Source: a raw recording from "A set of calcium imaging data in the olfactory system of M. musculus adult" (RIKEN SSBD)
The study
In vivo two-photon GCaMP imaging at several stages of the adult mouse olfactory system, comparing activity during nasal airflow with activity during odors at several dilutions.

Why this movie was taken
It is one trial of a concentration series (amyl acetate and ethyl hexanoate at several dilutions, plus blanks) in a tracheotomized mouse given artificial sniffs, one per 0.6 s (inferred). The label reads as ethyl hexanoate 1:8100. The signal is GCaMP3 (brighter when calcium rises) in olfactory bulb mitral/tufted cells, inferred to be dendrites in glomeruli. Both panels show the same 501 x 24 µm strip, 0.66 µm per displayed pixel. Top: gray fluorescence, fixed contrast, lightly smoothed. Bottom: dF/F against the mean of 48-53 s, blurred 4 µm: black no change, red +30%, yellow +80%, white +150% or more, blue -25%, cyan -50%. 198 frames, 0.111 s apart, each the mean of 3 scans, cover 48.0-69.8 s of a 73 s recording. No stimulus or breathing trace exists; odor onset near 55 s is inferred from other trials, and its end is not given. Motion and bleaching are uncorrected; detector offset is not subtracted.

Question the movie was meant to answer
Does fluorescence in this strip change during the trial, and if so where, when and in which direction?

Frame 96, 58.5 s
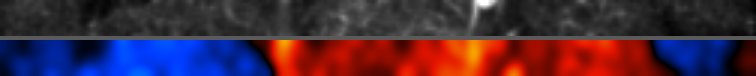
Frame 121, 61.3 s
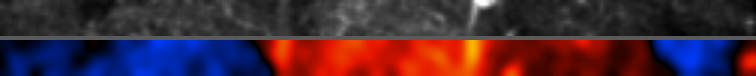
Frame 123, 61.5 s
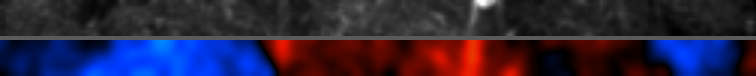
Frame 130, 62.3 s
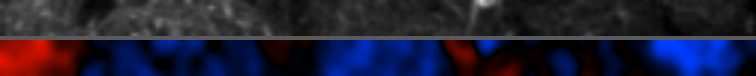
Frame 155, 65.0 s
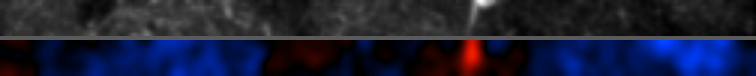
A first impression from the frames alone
Brief odor excitation turns into a loss of calcium and airflow beat that outlasts the odor by about 7 s in one glomerulus. The far glomerulus beat with airflow before the odor and rose by about 20% on the second odor sniff (55.7 s). It was below baseline from about 57 s, stayed near -15 to -18% with almost no beat from about 61 s to 68.7 s, and eased to about -10% only at the end. The large glomerulus regained its full beat by about 63 s. According to the notes, the far one also dims in a blank but recovers there near 61.8 s, so the late part probably follows the odor. Lasting presynaptic inhibition, sensory axons left less responsive, or a long hyperpolarization are possible (inference). Caution: the fine bright fibres seen in this glomerulus before and early in the odor are hard to see in the gray panel from about 58 s, so a local focus change is a real alternative.

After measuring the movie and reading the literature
Glomerulus loses airflow beat after odor
In one mouse, one odor-processing unit of the olfactory bulb stayed dim and lost more than half of its breath-by-breath calcium rhythm for the last 5 to 8 seconds recorded after the odor response, in 4 of 4 odor trials and not in the one no-odor trial, but whether traces of odor were still in the nose could not be tested.

Before odor, the far glomerulus brightens with each artificial sniff. With ethyl hexanoate 1:8100 it rises for about two sniffs, sinks below its starting level from about 57 s, briefly beats strongly again at 59-60 s, and from about 61.5 s sits on a low floor. The colour panel puts the floor at -16%, as the reader said. The beat shrinks to 0.29 of its earlier size in both panels but stays above noise, so it is reduced and not lost. The large glomerulus regains its beat. The next glomerulus toward the middle does not.

The same far glomerulus ends low, with less than half its beat, in 4 of 4 odor trials: 0.27, 0.44, 0.06 and 0.34. The one blank ends at 0.87 after dimming only during 55-62 s. Other glomeruli do this in 2 of 16 odor glomerulus-trials. The claim is therefore about one glomerulus in one mouse.

Could processing have made it? Averaging three scans and the fixed gray scale apply equally to all times and places and cannot remove a beat selectively; the two panels agree on the ratio. They disagree on the size of dimming, so the true fraction is unknown. The excerpt ends at 69.8 s and hides the recovery. Blur fails as an explanation: matching the texture loss leaves mean brightness nearly unchanged, while the real mean fell to 0.61. Axial movement is not fully modelled.

Several results count against my reading. Excitation does not predict beat loss (rho -0.10, n = 20), and the middle glomerulus beats 1.5-3.4 times more strongly after odor. In this movie the loss map does not resemble the odor-gain map (-0.02), unlike the other three odor trials. The far glomerulus falls together with its neighbour (r 0.98) and the dark gap between them also dims, so some of the dimming may be scattered light; Aa 1:100 shows that the neighbour is not required. Here the floor comes about 4 s after excitation ended, near the presumed odor end. The suppression during the blank and the late rise of the middle glomerulus leave traces of odor as a serious rival.

The cause is untested. Reduced sensory-axon input is my preferred inference, because a study of the same cells found suppression often accompanied by less glutamate (PMC8059884). It needs an input sensor, a stimulus trace and repeated blanks, none available here.

Adaptation and suppression after odor are known (PMC4585128). What may be new is the loss of airflow-locked calcium beside neighbours that keep it. The likely source paper and PMC3761593 could not be read.

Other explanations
1) Residual low odor that suppresses this glomerulus. For: the mid glomerulus is raised late in all 4 odor trials (+20, +136, +78, +137%); the far one is suppressed in the blank (-24% at 55-62 s) and before its late excitation in Ehx 1:100 (-23 and -14% per cycle). Against: at 62.5-65 s in Ehx 1:8100 mid (-1%) and large (-4%) sit at baseline while far is on its floor. Not testable without a stimulus trace. About 30%.
2) Bulb inhibition. For: other glomeruli rise while this one falls. Against: no rise of mid, large or x 540-640 is needed at 62.5-65 s in Ehx 1:8100, though left is +15%; PMC8059884 found little evidence for it. Glomeruli outside the strip are unseen. About 15%.
3) Loss of scattered light from a neighbour. For: in this movie far and x 540-640 fall together at 58-63 s (r 0.98), and the dark gap between them also dims (0.032 to 0.018 gray), so part of the dimming may be diffuse. Against: in Aa 1:100 the correlation is -0.52 and x 540-640 keeps 0.89 of its beat while far falls to 0.44. May explain part of the size, unlikely the whole.
4) Axial motion or focus. For: texture correlation falls to 0.80-0.87. Against: blur test above, at most 1 px lateral shift, repetition at trial-specific times. About 5%.
5) Bleaching: rejected; other glomeruli recover and far starts to rise at the end.
6) Long mitral/tufted after-hyperpolarization: not tested, about 5%.

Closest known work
Nearest opened: PMC8059884. Same: MT glomerular calcium falls below baseline together with reduced glutamate, OSN adaptation being one listed cause. Differs: its suppression measure ends 500 ms after odor; the passages read do not treat seconds-long loss of airflow beat.
PMC4585128 (opened): 30 s odor lowers later glomerular odor responses for minutes, peripheral in origin. Differs: test odor pulses, not airflow beat.
PMC13116878 (opened): basal glomerular activity depends on OSN firing and airflow. Differs: no within-trial post-odor loss in the passages read.
PMC11908152 (opened): concentration can turn MT suppression into excitation; relevant to the residual-odor rival.
PMC3610170, PMC4672005, PMC6397952 (opened): sniff-locked responses, adaptation, and responses to concentration decreases; no matching case in passages read.
Patterson et al. 2013, PMC3761593 (unavailable): its title reports a persisting odor afterimage; possibly the closest, not read.
Left as new: the glomerulus-specific post-odor reduction of airflow-locked calcium beside glomeruli that keep or gain it, not found in passages read.

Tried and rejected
Drift: best shifts in the far ROI 0 or 1 px in the odor trials printed (output was cut before the last part of Aa 1:900 and the blank's window results). Black clipping: 0.06-0.2% of far-ROI samples are zero after 63 s in the odor trials. Bleaching rejected. Synthetic blur fails to reproduce the dimming. 'Excitation predicts beat loss' rejected. Matching the loss map to the odor-gain map: r 0.70-0.77 in three trials, -0.02 in this movie, so that test does not support a calcium origin in this movie. Gray-panel -38% not used as a true size. First-draft claim that the floor always follows the glomerulus's own excitation was withdrawn. All ten searches used.

